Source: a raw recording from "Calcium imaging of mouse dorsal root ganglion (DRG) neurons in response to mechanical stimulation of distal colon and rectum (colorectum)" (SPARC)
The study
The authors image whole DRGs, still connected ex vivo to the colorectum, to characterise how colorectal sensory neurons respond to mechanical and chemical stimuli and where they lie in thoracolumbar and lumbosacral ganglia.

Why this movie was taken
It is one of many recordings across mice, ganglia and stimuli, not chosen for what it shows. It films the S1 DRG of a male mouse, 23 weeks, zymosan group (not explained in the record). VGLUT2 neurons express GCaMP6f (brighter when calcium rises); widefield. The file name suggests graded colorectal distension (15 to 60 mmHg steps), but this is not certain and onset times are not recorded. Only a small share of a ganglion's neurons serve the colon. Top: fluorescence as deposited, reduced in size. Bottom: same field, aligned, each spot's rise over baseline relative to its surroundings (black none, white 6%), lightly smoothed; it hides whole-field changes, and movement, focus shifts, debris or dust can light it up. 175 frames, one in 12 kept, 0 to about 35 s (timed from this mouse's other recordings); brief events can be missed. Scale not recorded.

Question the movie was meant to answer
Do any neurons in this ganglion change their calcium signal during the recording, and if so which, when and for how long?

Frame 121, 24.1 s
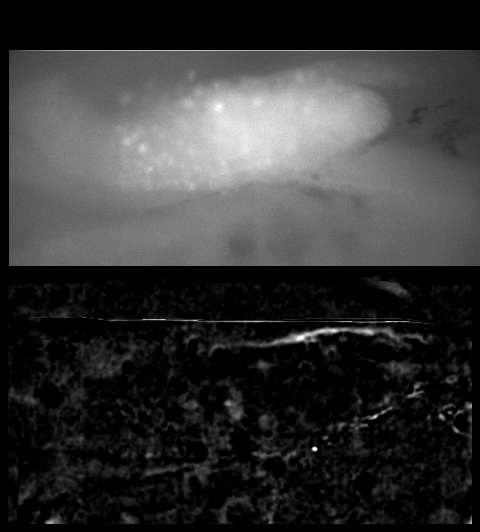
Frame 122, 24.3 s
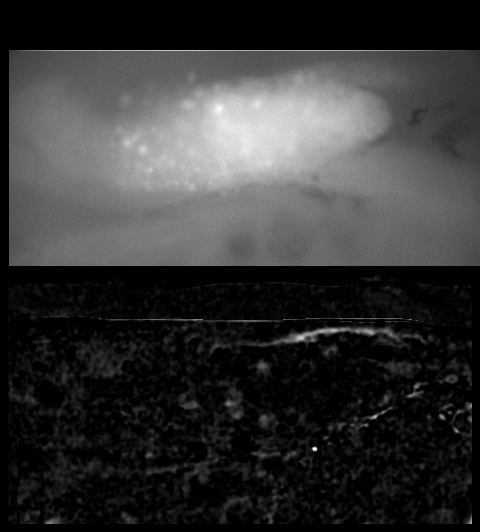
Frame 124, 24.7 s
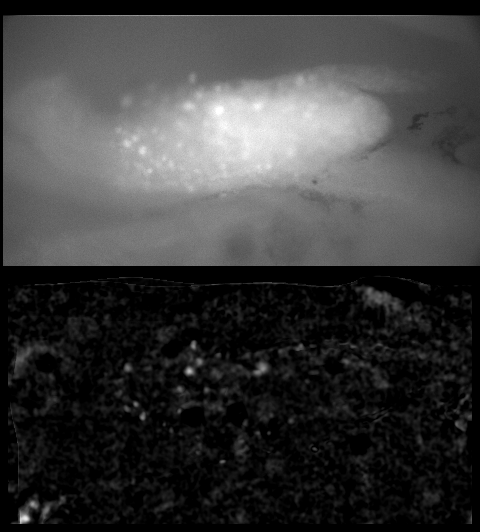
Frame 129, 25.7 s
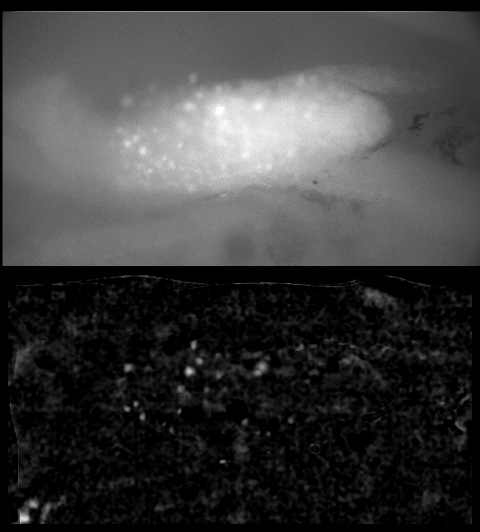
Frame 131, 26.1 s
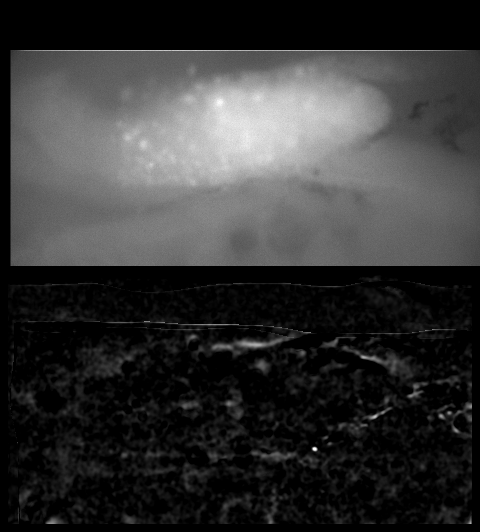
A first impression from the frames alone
One S1 neuron enters a bout of raised calcium lasting about 10 s, starting late in a hold rather than with any pull. Frames: the site is at background in the second hold and in the rests after the first two releases. It begins to rise at about 22.9 s, some 3.5 s into the third hold while the tissue is nearly still, and reaches 2 to 3% over its surroundings within about 0.4 s. It stays raised through the release, the pause and (blurred) the fourth hold, with no added rise at the fourth pull. The cells that follow focus are dim when it first appears, so sharper focus does not explain it. Known: GCaMP6f usually falls within seconds after a short burst, so a plateau this long suggests repeated spiking or slow clearance. Inference: ongoing firing that is not simply driven by distension. My earlier notes record a neuron at the same place brightening before movement in another recording, which fits recurrent spontaneous bouts. Since the mouse belongs to a zymosan group, inflammation-linked ongoing activity is one idea among several. A delayed response to cumulative stretch, or input from another target, is still possible.

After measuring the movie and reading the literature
One sensory neuron repeatedly brightens, mostly unprompted
In one mouse sensory ganglion attached to the colon, one nerve cell brightens in all four recordings examined, and in three of the four the rise does not begin with any gut stretch or flow, which suggests, without proving, bouts of spontaneous firing.

What cannot be tested comes first. There is no spike recording, nerve block, colon label or usable control, so the firing, its origin and any link to zymosan are inference. The result is one cell in one ganglion of one mouse, with four events in four recordings.

In the main movie the rise is real. After realigning the raw panel, this soma steps up by about 2.4% within half a second at 22.9 s, in the middle of a steady hold. The tissue creeps slowly at the time, but the creep is gradual and the adjoining bright soma does not change. The soma is the extreme one of 1219 overlapping positions, within the hold and between two in-focus rests. The rise lasts about 11 s; its tail is uncertain, because the fourth hold is blurred and a little signal may remain at the end.

The same place brightens in all three other recordings of this ganglion, and in each none of 735 distant positions matches it. In one flow recording it begins at 1.3 s, four seconds before the tissue moves, and is over while flow continues. In the other flow recording it begins about 7 s after flow has stopped, in the last two or three frames only. In the other distension recording it begins on the first pull, then ignores the three stronger ones. So three of four onsets are away from a stimulus edge and one is not. With random timing, at least one of the two distension-run onsets would fall that close to a pressure edge about a third of the time, so the coincidence does not need a cause, but that event may have been evoked.

The source group's microscope can film two planes at once. 'Lyr1' and 'Lyr2' seem to be separate trials: their displacements are not proportional, and the large events do not appear at the same time in the partner file. Fast motion in the distension pair does correlate strongly at 0.4 s lag, as a programmed protocol would give. Two different cells at one place remain possible.

Repeated spiking is the likeliest cause, because the source group's single-spike transients last about 1.3 s. The frames kept are one in twelve, not averages, so they cannot create a bout of seconds, but they cannot show spikes either. Colon input, unseen contractions, cut axons of cells serving other organs and excitability of the soma all remain open.

Spontaneous transients in imaged ganglia are already described after somatic inflammation (PMC11017743) and nerve injury. The source paper, in the passages read, treats evoked responses only. What is left as new is the setting, so this is a new case of a known kind.

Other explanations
1. Movement, focus, dust or processing artefact: under 3%. Against: raw-panel measurement, single soma-sized spot, neighbour steady, and one event wholly before movement.
2. Evoked by distension or flow: about 10%. For: 1 of 4 onsets on a pull. Against: no rise at steps 1-2 of the main movie or 2-4 of Lyr1_2d; one onset about 4 s before flow, one about 7 s after it. Unrecorded prompts (spontaneous colon contraction, fluid handling, switching on the light before Lyr1_3s_S at 1.3 s) would look spontaneous. No other soma rose with it in that file, which argues against a general light effect.
3. Lyr1 and Lyr2 are two cameras on one trial, so two overlapping cells: about 3%. For: the microscope can do this, and fast motion in the 2d pair correlates 0.97 at 0.4 s lag, though a programmed protocol gives that too. Against: displacement is not proportional (63 against 47 rows in hold 4, 52 against 50 in hold 3); the shear pair is uncorrelated; at the time of the 9% Lyr1_2d event, Lyr2_2d shows +0.4% (SD 0.7%), and at the main event Lyr1_2d shows -0.15%. Mildly for: at the Lyr1_3s_S event Lyr2_3s_S shows +0.5%, about 2 SD, against its own start, but +0.06% against its late baseline.
4. Two different cells at one place in separate Lyr1 and Lyr2 trials: about 7%. Spot size differs (19 against 68 px); blur explains it but was not tested. Each would then have two events.
5. Discharge from cut axons or dissection: cannot be separated from colon input.
6. Calcium without spikes, or slow clearance: about 15%. Against: fast onset, plateau, second hump.
7. Zymosan: cannot be tested.

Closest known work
Nearest, opened in passages: PMC11017743, spontaneous calcium transients in mouse L4 DRG neurons in vivo after CFA, silenced by lidocaine on the nerve. Same: unprompted single-neuron transients in an imaged ganglion. Differs: somatic L4, GCaMP6s, origin proved by block. Left as new: only the setting, an S1 ganglion attached ex vivo to the colorectum, one cell seen in four runs.
PMC12140901 (opened in passages): clustered firing after nerve injury, also evoked in isolated ex vivo DRG. Differs: clusters, injury.
PMC3791392 (opened in passages): ongoing transients in colonic afferent endings under maintained stretch. Differs: endings, stretch-dependent.
PMC6513768 (opened in passages): same group, L5-S1 colorectal classes; evoked responses only in what was read.
PMC7991386 (opened in passages): source method paper.
PMC4071154 (opening only): zymosan mouse model, Fos in brain; no DRG imaging.

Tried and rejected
First registration hit its search limit in hold 4; repeated with a wider range. In Lyr2_3s_S the wider search also reached its 14 px limit during flow, so that file is not judged during flow; its event is outside flow. The automated duration for that file (11.2 s) was discarded as stimulus-period noise. In the regression screen the site ranked first in three files but only seventh in Lyr2_3s_S, behind flow-period motion residues. Two other sites in Lyr1_2d (y177 x219 at 22-24.5 s; y154 x266 at 31-34 s) rise without a counterpart elsewhere and were not pursued. The L1 saline and L5 zymosan screens were dominated by stimulus-locked change and slow fading.
Processing: frames are one in 12, picked rather than averaged, so onsets are known to about 0.2 s and single spikes cannot be resolved. The bottom panel's smoothing and alignment could mislead, but every number here except the panel comparison in a check is from the raw panel, which is itself 8-bit and reduced in size. Time base is borrowed from this mouse's other recordings.

